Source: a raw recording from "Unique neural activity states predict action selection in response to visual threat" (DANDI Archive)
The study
The authors repeatedly show behaving adult fruit flies a looming visual object, a model of an approaching threat, while recording calcium signals across the brain by volumetric two-photon imaging. They ask how activity across the brain relates to the threat and to the fly's next action.

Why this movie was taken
It is one of several such recordings, one fly each (here fly-239, 5 days old, sex not given), not chosen for what it shows. GCaMP6f brightens with neural calcium. The view is the central brain with an optic lobe at either side. Left: fluorescence, fixed contrast. Right: dF/F against the first 1.5 s, orange up, blue down, black zero, range ±5.2%. The clip averages 198 presentations, about 7.5 s apart, and runs 0 to 7 s in 0.1 s steps; the loom is on from 2.0 to about 3.0 s (alignment good to about 0.5 s). Volumes took 0.53 s and time is smoothed (0.2 s Gaussian), so fine timing is blurred. Planes are averaged over 150 µm of depth; single cells are not resolved. Pixels are 1.31 µm after enlargement (samples 7.8 µm apart). Slow drift was removed, motion was not corrected. Mottling is photon noise, paired orange and blue edges can be brain movement, and even change outside the brain is probably screen light. Fly movements are not in the file; the picture may be rotated or mirrored.

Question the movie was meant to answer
Does the calcium signal change around the looming stimulus, and if so where, when and in which direction?

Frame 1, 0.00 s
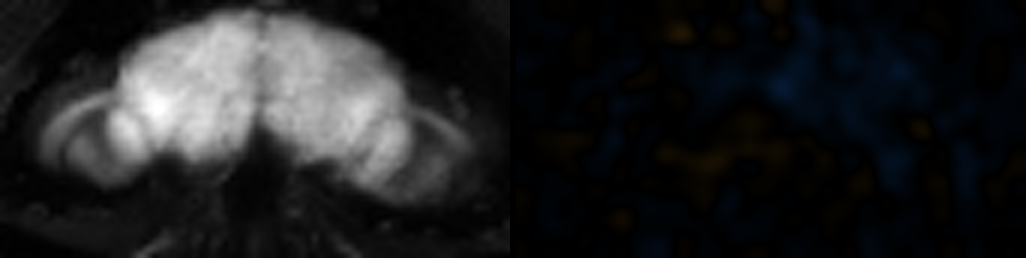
The fly's brain is between threats, with calcium close to its pre-stimulus level. The two hemispheres of the central brain meet at the midline and glow strongly with GCaMP6f, while the optic lobes flank them as dimmer, curved layers of neuropil with rounder, brighter lobes on their inner side, probably the lobula complex. Resting brightness reflects how much indicator and neuropil is present as well as calcium, so the bright central brain is not necessarily the most active part.

In other fly work, motion signals pass through the layered optic lobes to looming-sensitive visual projection neurons, such as LC4 and LPLC2. Their axons end in optic glomeruli of the lateral central brain, where they contact descending neurons that drive escape, including the giant fibre. Other circuits there can weigh the threat against the fly's state and ongoing walking. The loom at 2 s will test how far this activity spreads beyond the visual pathway.

For now, dF/F shows only faint patches, slightly below baseline across the upper central brain, more in one hemisphere, and slightly above along its lower edge. These are probably noise, small movements or a remnant of the previous loom, which began about 5.5 s earlier.

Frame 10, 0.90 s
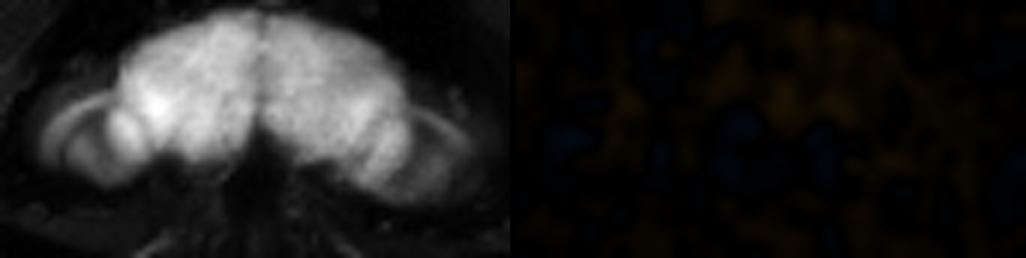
The brain stays at rest, with no calcium event while it awaits the loom. The upper central brain, slightly below baseline at first, more so in one hemisphere, drifts to slightly above it by about 0.8 s, while tissue along the lower midline drifts the other way. Both changes are a small fraction of the ±5.2% range. Because the baseline is the mean of this same period, any slow trend must cross zero within it, so the change of sign does not mean that neurons switched on.

The upper drift could be a faint recovery from the previous loom, or a slow change in ongoing activity. A sideways shift of the brain explains almost none of the pattern, although movement in depth and noise could still contribute to both drifts. The optic lobes show no consistent change, as expected before visual motion arrives. This wander sets the level that a loom response must clearly exceed.

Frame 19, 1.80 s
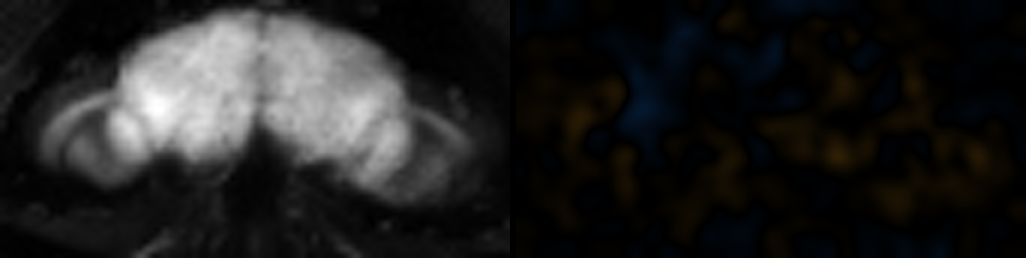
The brain still shows no clear threat response just before the loom, but slow, uneven changes are now slightly larger than before. From about 1.2 to 1.4 s, calcium signal dips in the lateral central brain of one hemisphere, near its border with the optic lobe. The dip deepens and spreads upward by 1.8 s, while the lower central brain of the other hemisphere rises faintly. Both remain a small part of the ±5.2% range.

The dip could be a real fall in activity near the optic glomeruli, perhaps tied to the fly's behaviour or to anticipation of a regular stimulus. However, a weak rise lies just across the border in the optic lobe. A slight sideways shift there, of about 0.1 µm, would account for only about a quarter of this local pattern, so movement may contribute but is unlikely to be the whole cause; a slow fluctuation remains possible. Temporal blurring and alignment error could pull some loom signal forward, though hardly to 1.2 s. The upper-brain rise has largely faded, with parts now below baseline, which argues against a steady recovery from the previous loom.

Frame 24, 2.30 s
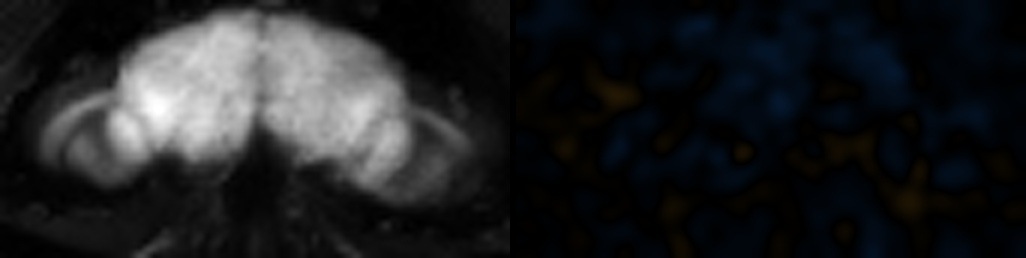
The brain shows no clear rise in calcium in the first 0.3 s of the loom. Instead, the signal slips slightly below baseline across much of the upper central brain, now in both hemispheres. This weak decrease builds gradually from about 2.0 s and is no larger than the earlier drifts. The lateral dip in one hemisphere fades over the same period, so it looks more like a passing fluctuation or movement than the start of a threat response. The faint rise low in the other hemisphere also shrinks.

The missing rise does not mean that the visual neurons are silent. A looming object usually starts small and drives expansion detectors most strongly as it grows, and GCaMP6f, the slow volumes and the alignment error could hide a brief early response. The broad decrease could be mild inhibition or less ongoing activity, but it faintly continues beyond the brain's upper edge, so less stray screen light or slow drift could contribute.

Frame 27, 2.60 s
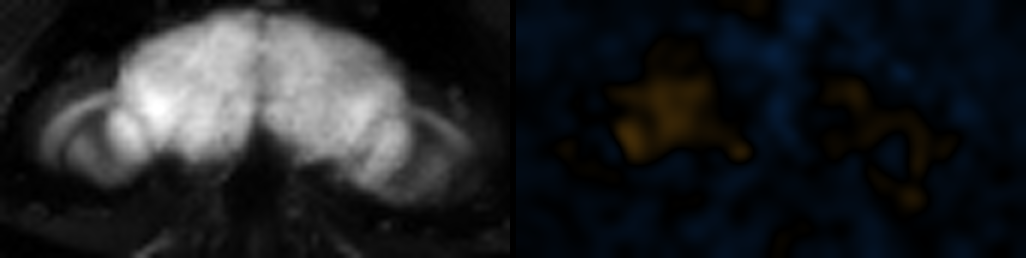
The brain now begins what looks like its first threat response. Calcium climbs in the lateral and middle parts of one hemisphere, apparently the one that dipped before the loom. A faint rise at 2.4 s becomes a broad patch by 2.5 s and strengthens at 2.6 s, peaking in the rounded lobe bordering the optic lobe, though it is still only a modest part of the ±5.2% range. The other hemisphere rises more weakly and patchily, partly where signal was already raised.

The location fits visual projection neurons driving the optic glomeruli and their central partners as the object expands, but neither cell identity nor a visual-to-central sequence can be read here. The outer optic lobe layers show no clear rise, perhaps because their responses are brief or mixed. The asymmetry could reflect loom direction or the fly's behaviour.

The rise fills tissue without an equal paired fall, so movement explains it less well. The tissue-free surroundings dim evenly, as if the growing object reduced stray screen light. The upper brain beside the midline falls at least twice as far, however, so part of its decrease probably has another cause, such as inhibition or less ongoing activity.

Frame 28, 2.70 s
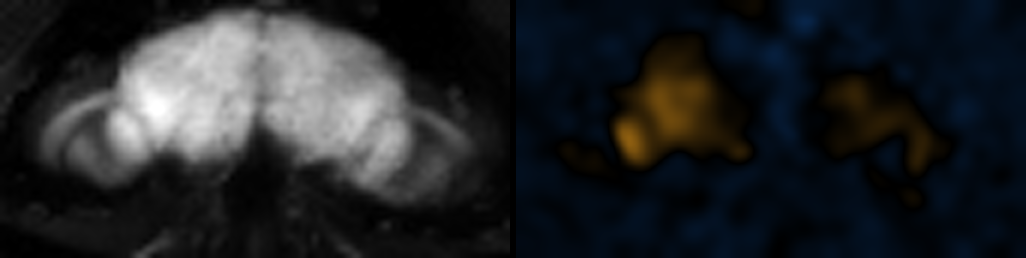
The fly's looming response is now building quickly. Calcium in the more active hemisphere roughly doubles its rise in 0.1 s, to about half the display range at its peak, well above the earlier drifts. Two centres stand out, separated by a dimmer gap: the rounded lobe bordering the optic lobe, probably lobula complex, and a broader lateral central-brain region whose weaker edge spreads upward. They strengthen together, as expected if visual projection neurons excite central partners as the object expands, but slow volumes and smoothing would hide a delay between them.

The other hemisphere shows a weaker, more continuous arc from central brain to its own lateral lobe, so the response is bilateral but uneven. Its isolated low spot fades, so that was probably leftover fluctuation. The upper brain beside the midline falls to about a quarter of the range below baseline, some three times as far as the dimming surroundings, which argues against a brain-wide arousal surge and suggests a local decrease alongside the excitation. The outer optic lobe adds only a faint patch.

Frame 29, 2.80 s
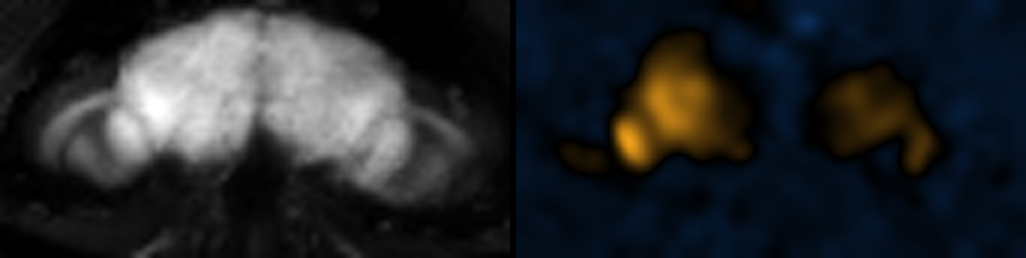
The looming response keeps strengthening mostly in place, so the same neurons are probably being driven harder as the object nears full size, rather than activity sweeping into new territory. In the more active hemisphere, calcium in the probable lobula complex climbs from about half the display range to close to its +5.2% limit. The lateral central brain rises by a similar factor to about three-quarters. This parallel growth fits visual projection neurons exciting central partners, though feedback or a shared behavioural signal could add to it, and GCaMP6f also accumulates signal from ongoing firing.

The central response now resolves into a stronger lateral band, possibly including optic glomeruli, and a weaker patch nearer the midline. A small spot at the lower medial edge barely changes, so it may not belong to the response.

The other hemisphere gains more modestly, in its central brain and lateral lobe, so the asymmetry widens. The decrease beside the upper midline deepens to almost a third of the range, while the surroundings dim by only about a tenth, so inhibition or reduced ongoing activity may be developing there during the loom. A small patch in the outer optic lobe grows but stays weak, and the curved outer layers do not rise.

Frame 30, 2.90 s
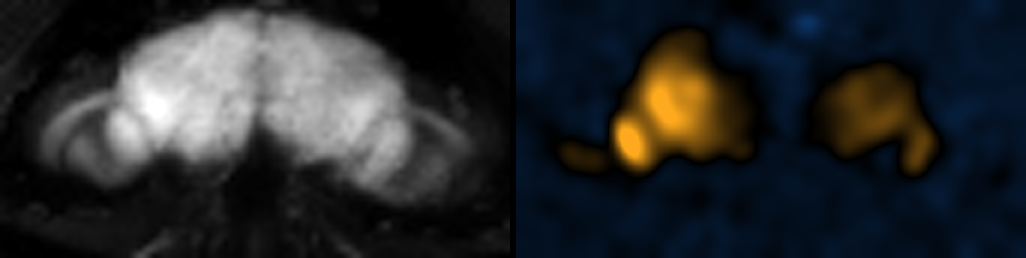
The looming response is still growing as the object nears full size, and the lateral central brain now joins the probable lobula complex at the display limit. In the more active hemisphere, dF/F in both passes +5.2%, but the fluorescence itself puts the lobula complex ahead, at roughly +9% against +6% for the lateral central brain. The strongest central activity forms an elongated band beside the optic lobe border, a plausible place for the optic glomeruli, though averaging through depth leaves that unproven. The patch nearer the midline climbs from a little over half to about four-fifths of the range, so probable downstream partners are still gaining drive, or GCaMP6f is still accumulating signal.

The other hemisphere also strengthens, mainly in its central brain, but stays under half the range. Similar proportional gains on both sides suggest one shared response, unequally strong. The small lower medial spot stays level as its surroundings rise, supporting its being separate. The outer optic lobe's small patch also strengthens clearly, although the display understates dim tissue, so this visual region does take part. The decrease beside the upper midline deepens to about a third of the range.

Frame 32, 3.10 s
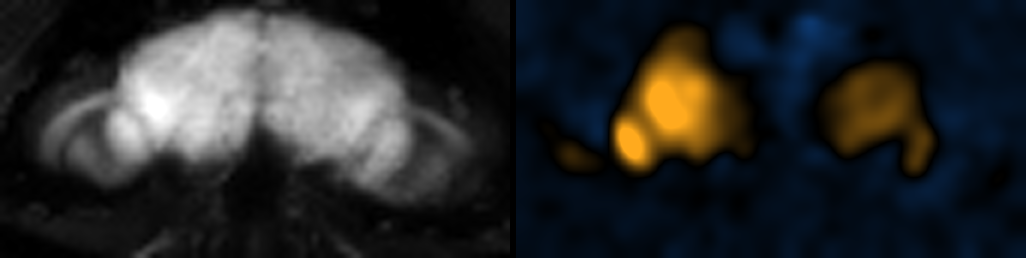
The looming response peaks at about 3.0 s, as expansion ends, and has begun to ease by 3.1 s. In the more active hemisphere, the lateral central-brain area beyond +5.2% widens until 3.0 s and then shrinks slightly, as does the area in the probable lobula complex; the fluorescence itself peaks near +10% in the lobula complex and +6 to 7% in the central brain. The patch nearer the midline levels off just below the display limit. Visual drive is probably easing, while GCaMP6f's slow decay keeps the signal high.

The weaker hemisphere also peaks at 3.0 s, still under half the range, but its lateral lobe then loses nearly a fifth while its central brain barely falls. The outer optic lobe patch stops growing. Both sides therefore turn over at nearly the same time.

The upper medial brain keeps falling on both sides of the midline even as the tissue-free surroundings start to brighten again. Stray light or drift therefore cannot explain this fall. Inhibition, or less ongoing activity if the fly pauses walking, is possible, but brain movement in depth could also contribute.

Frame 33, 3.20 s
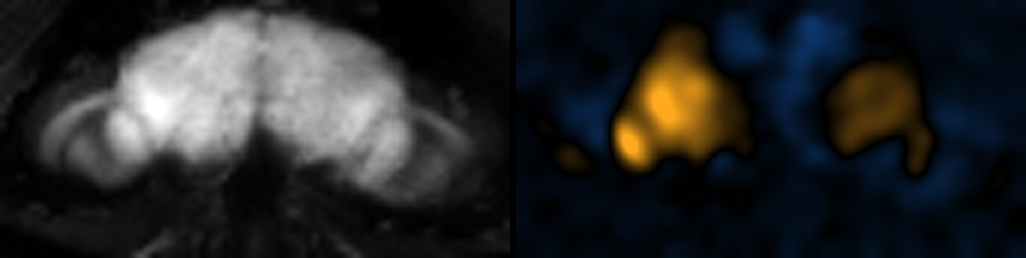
The looming response has passed its peak and begins to decay, about 0.2 s after expansion ended. In the more active hemisphere, the areas beyond +5.2% shrink in both the lateral central brain and the probable lobula complex, and the patch nearer the midline falls from just below the limit to about four-fifths of it. The other hemisphere loses proportionally more: about a quarter of its central rise and a third of its lateral lobe's. Both sides decline together, as expected if visual drive to a shared pathway has eased, but the steeper loss on the weaker side suggests that a decrease is being added there. GCaMP6f unbinding calcium, plus temporal smoothing, probably makes neuronal firing look longer-lasting than it was. The shrinkage is largely in place, with no sign of activity passing to a new region.

Meanwhile the decrease beside the midline extends downward, and weak decreases flank both lateral lobes while the surroundings brighten. Inhibition or reduced ongoing activity could outlast the excitation, but those next to response edges could equally be slight brain movement.

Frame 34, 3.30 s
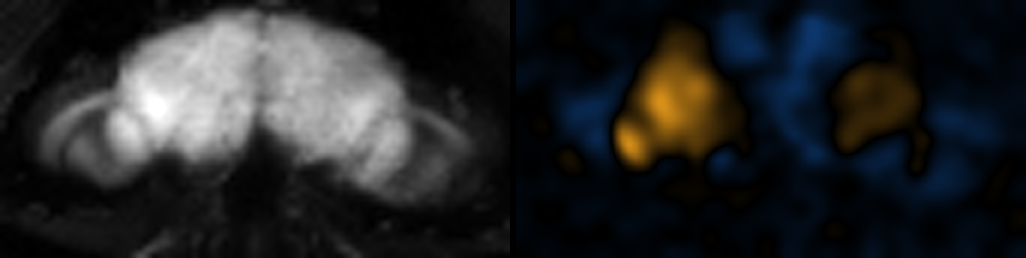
The looming response now decays quickly on both sides. In the more active hemisphere, the probable lobula complex and lateral central brain both drop back inside the display range, to similar levels of about 85%. The patch nearer the midline falls from about four-fifths to two-thirds, losing nearly a quarter in 0.1 s. That is at least as fast as GCaMP6f's own decay in fly motor terminals after strong stimulation, with a half-time of about 0.4 s (PMC4846379), so the neurons' firing has probably already dropped sharply, with little sign of sustained activity. The other hemisphere dims less in absolute terms but by a similar or larger fraction, and its central patch and lateral lobe both shrink.

Meanwhile calcium signal falls further below baseline around the response: beside both lateral lobes, under the weaker hemisphere's patch and at the lower medial edge of the stronger one. These decreases deepen as the excitation fades and while stray light recovers, so they follow a different time course from both. Delayed inhibition could do this, or movement in depth as the fly reacts; a sideways shift of the whole brain explains almost none of it.

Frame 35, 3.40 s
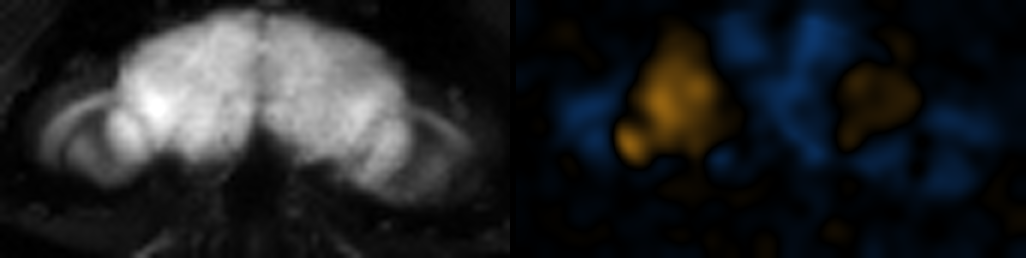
The looming response keeps collapsing. In the more active hemisphere, the probable lobula complex and lateral central brain both fall from about 85% to under 60% of the display range, a loss of a third in 0.1 s. The patch nearer the midline drops from about two-thirds to just under half, losing about a quarter in each of the last two steps when judged from the fluorescence itself. That steady rate fits a simple exponential decay with little firing left; the faster loss farther out suggests that a growing decrease is being added to the indicator's decay there.

The weaker hemisphere supports this: its lateral lobe has lost nearly all its rise, and below-baseline signal spreads around it and over the neighbouring optic lobe. GCaMP6f decay alone cannot take tissue below baseline, so inhibition, reduced ongoing activity or brain movement must contribute. The midline decrease changes little, and the stronger side still fades in place.

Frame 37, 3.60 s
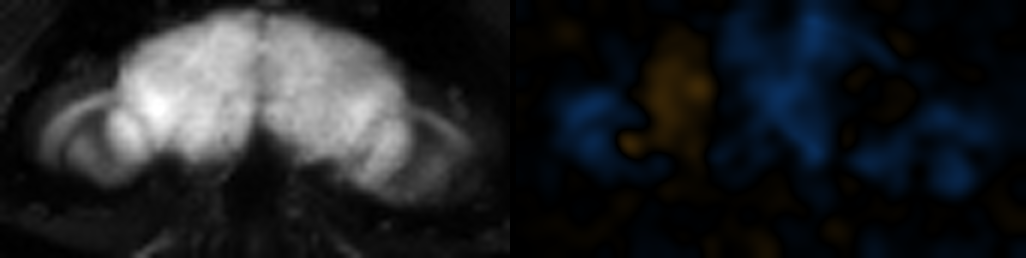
The looming response is almost over, and a below-baseline state is replacing it across much of the brain. In the weaker hemisphere the rise has practically vanished. In the stronger one, the probable lobula complex and lateral central band fall from just under 60% of the display range to around a fifth. The patch nearer the midline falls more slowly and now slightly exceeds the lateral band, reversing their order. Downstream neurons there may fire a little longer, or simply receive less of the superimposed decrease.

That decrease now covers both optic lobes and a broad midline zone, and creeps inward over the edges of the fading response. It is similar on both sides and largely confined to tissue, so a sideways brain shift or screen light explains it poorly. Shared inhibition or reduced ongoing activity, perhaps with the fly's changed walking, becomes more plausible, but brain movement in depth could also dim both sides.

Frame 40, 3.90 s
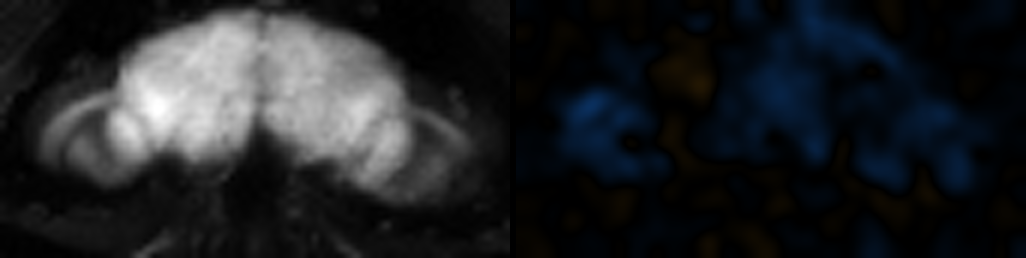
The looming response is now down to a faint remnant, and the below-baseline state has stopped deepening. In the stronger hemisphere, the probable lobula complex reaches baseline by 3.9 s. The central rise shrinks and nearly splits into a thin lower strip and an upper patch at roughly a tenth of the display range. The part nearer the midline lasts longest and fades more slowly than before, as GCaMP6f's decaying tail would, though slightly prolonged firing of downstream neurons is also possible.

The weaker hemisphere's response area slips just below baseline, so the decrease now covers tissue that was recently excited. Recovery has begun unevenly: the midline decrease and the weaker hemisphere's optic lobe both ease by roughly a third from 3.6 s, while the stronger hemisphere's optic lobe stays as low as before. This regional difference hints at more than one contribution: perhaps adaptation or lingering inhibition in the strongly driven visual neurons, and changing behavioural state centrally. Brain movement in depth could also affect regions unequally.

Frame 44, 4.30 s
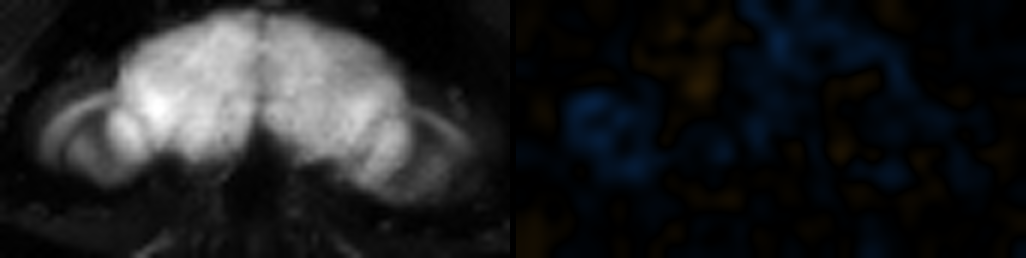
The brain is recovering from the below-baseline state, but unevenly. Calcium signal rises steadily back toward baseline through the midline zone and the weaker hemisphere's optic lobe, leaving only shallow decreases, mainly along the upper medial brain. The stronger hemisphere's optic lobe recovers least, and its probable lobula complex, at baseline at 3.9 s, now joins the decrease.

The two sides now part company, so a single shared cause, such as reduced arousal or a brain shift in depth, fits less well than it did at 3.6 s. The deficit lasts longest on the side that responded most, which suggests adaptation or lingering inhibition in its visual neurons, although uneven brain movement remains possible.

In the stronger hemisphere, the thin lower strip of the central remnant fades. The upper patch stops decaying and spreads faintly to the brain's edge, so it is probably no longer GCaMP6f's tail alone. A faint rise also grows within the weaker central brain. Both match the pre-loom drifts in size, so renewed activity is unproven.

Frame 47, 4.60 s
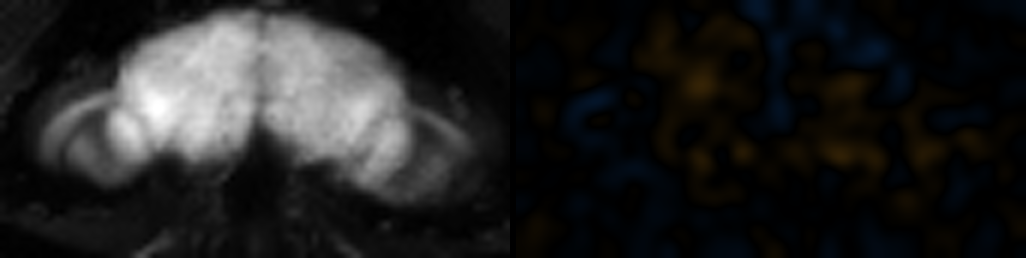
The brain has nearly recovered from the below-baseline state, and its central regions now drift slightly above baseline on both sides. In the stronger hemisphere, the optic lobe catches up steadily, its probable lobula complex returns almost to baseline, and only a weak deficit remains along the outer curved layers, whereas the weaker side's optic lobe is already at baseline. In the central brain, shallow decreases persist at the midline and in the upper part of the weaker hemisphere instead. Lasting adaptation after a strong response could therefore account for the optic-lobe lag, but not for every remaining deficit.

The central rise grows smoothly and spreads in both hemispheres, reaching about a fifth of the display range, with similar strength on each side. It therefore does not repeat the lopsided looming response, and GCaMP6f's decaying tail cannot make signal grow. Rebound from inhibition, or activity linked to the fly resuming or changing its movement, is possible. However, the rise only slightly exceeds the pre-loom drifts, so slow fluctuation or brain movement could still explain it.

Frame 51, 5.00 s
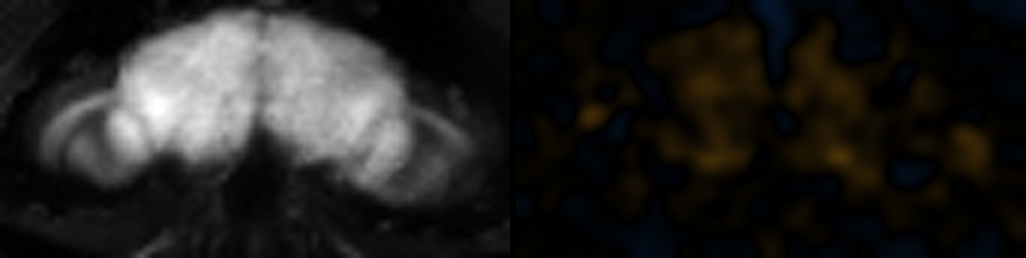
The central brain now develops a weak, broad rise instead of returning straight to baseline. Calcium fills in the earlier gaps across both hemispheres, so separate patches merge into two nearly matching areas, and their peaks climb to about a quarter of the display range. Tissue above a tenth of the range grows from about 6% to 30% of the brain, so the main change is more tissue joining at a low level, unlike the focal, lopsided looming response. Its symmetry fits a shared influence such as changed walking or arousal, or rebound from the preceding decrease, but none of these can be tested here.

The midline deficit narrows and breaks into an upper strip and a small lower spot, as neighbouring tissue rises. The optic lobes do not simply follow: the deficit in the stronger hemisphere's lobe mostly clears, leaving a small rise, while a patch strengthens in the outer part of the other. Both lie near small decreases, so slight movement or noise could contribute. The central rise is only modestly stronger at its peaks than the pre-loom drifts, but far wider.

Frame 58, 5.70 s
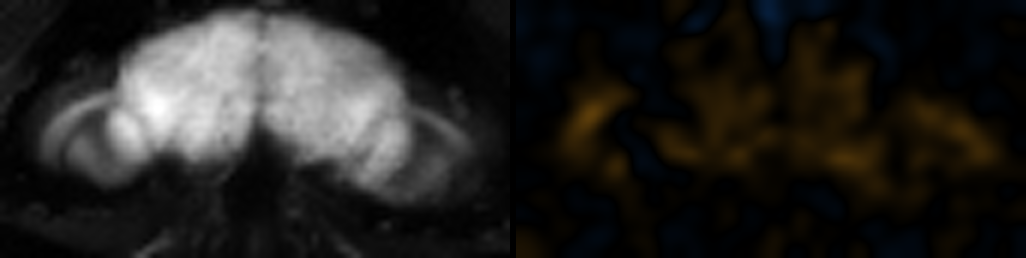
The optic lobes now rise along with the central brain, and this growth is the main change. In the formerly stronger hemisphere, the small rise extends smoothly along the curved outer neuropil, reaching about a third of the display range at its peak. In the other lobe, the outer patch grows inward, fills a former deficit and becomes a broad arc at about a quarter. Steady, bilateral growth that follows tissue makes noise, which I offered at 5.0 s, less likely, and stray light fits poorly because the surroundings do not rise.

The layout does not repeat the threat response, which peaked in the probable lobula complex; that lobe now sits at baseline, with a shallow decrease along its outer border. Recovery from post-loom adaptation, or modulation by walking as seen in other fly work, is possible. A sideways shift explains only a small part of the pattern, though movement in depth could add to it.

The central rise holds its strength but thins in the upper stronger hemisphere. The lower midline spot clears, while the upper strip deepens to about a quarter of the range by 5.5 s and is only starting to ease.

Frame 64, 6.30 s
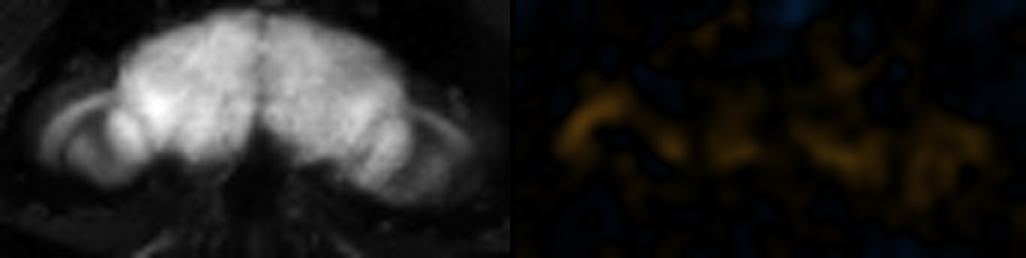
The central brain now loses much of its late rise from above, while the optic lobes largely keep theirs, so the two components separate. Calcium falls gradually toward baseline in the upper part of both hemispheres, and a shallow decrease broadens beside the upper midline by 6.3 s. Bands along the lower central brain persist at about a fifth of the display range. A single brain-wide arousal signal fits this less well than several slow regional influences.

In the formerly stronger hemisphere, the outer optic lobe rise roughly holds its strength and extends inward to the bright rounded lobe, arching over a very faint decrease along that lobe's outer border. The other lobe's arc becomes patchier and shifts lower. Persistent modulation or recovery from adaptation is possible, but these neighbouring opposite changes, and a thin rise along the brain's upper edge with a decrease just inside, leave slight movement as a real alternative.

The low-upper, high-lower layout faintly resembles 0.0 s, hinting that the early pattern was partly carried over between looms.

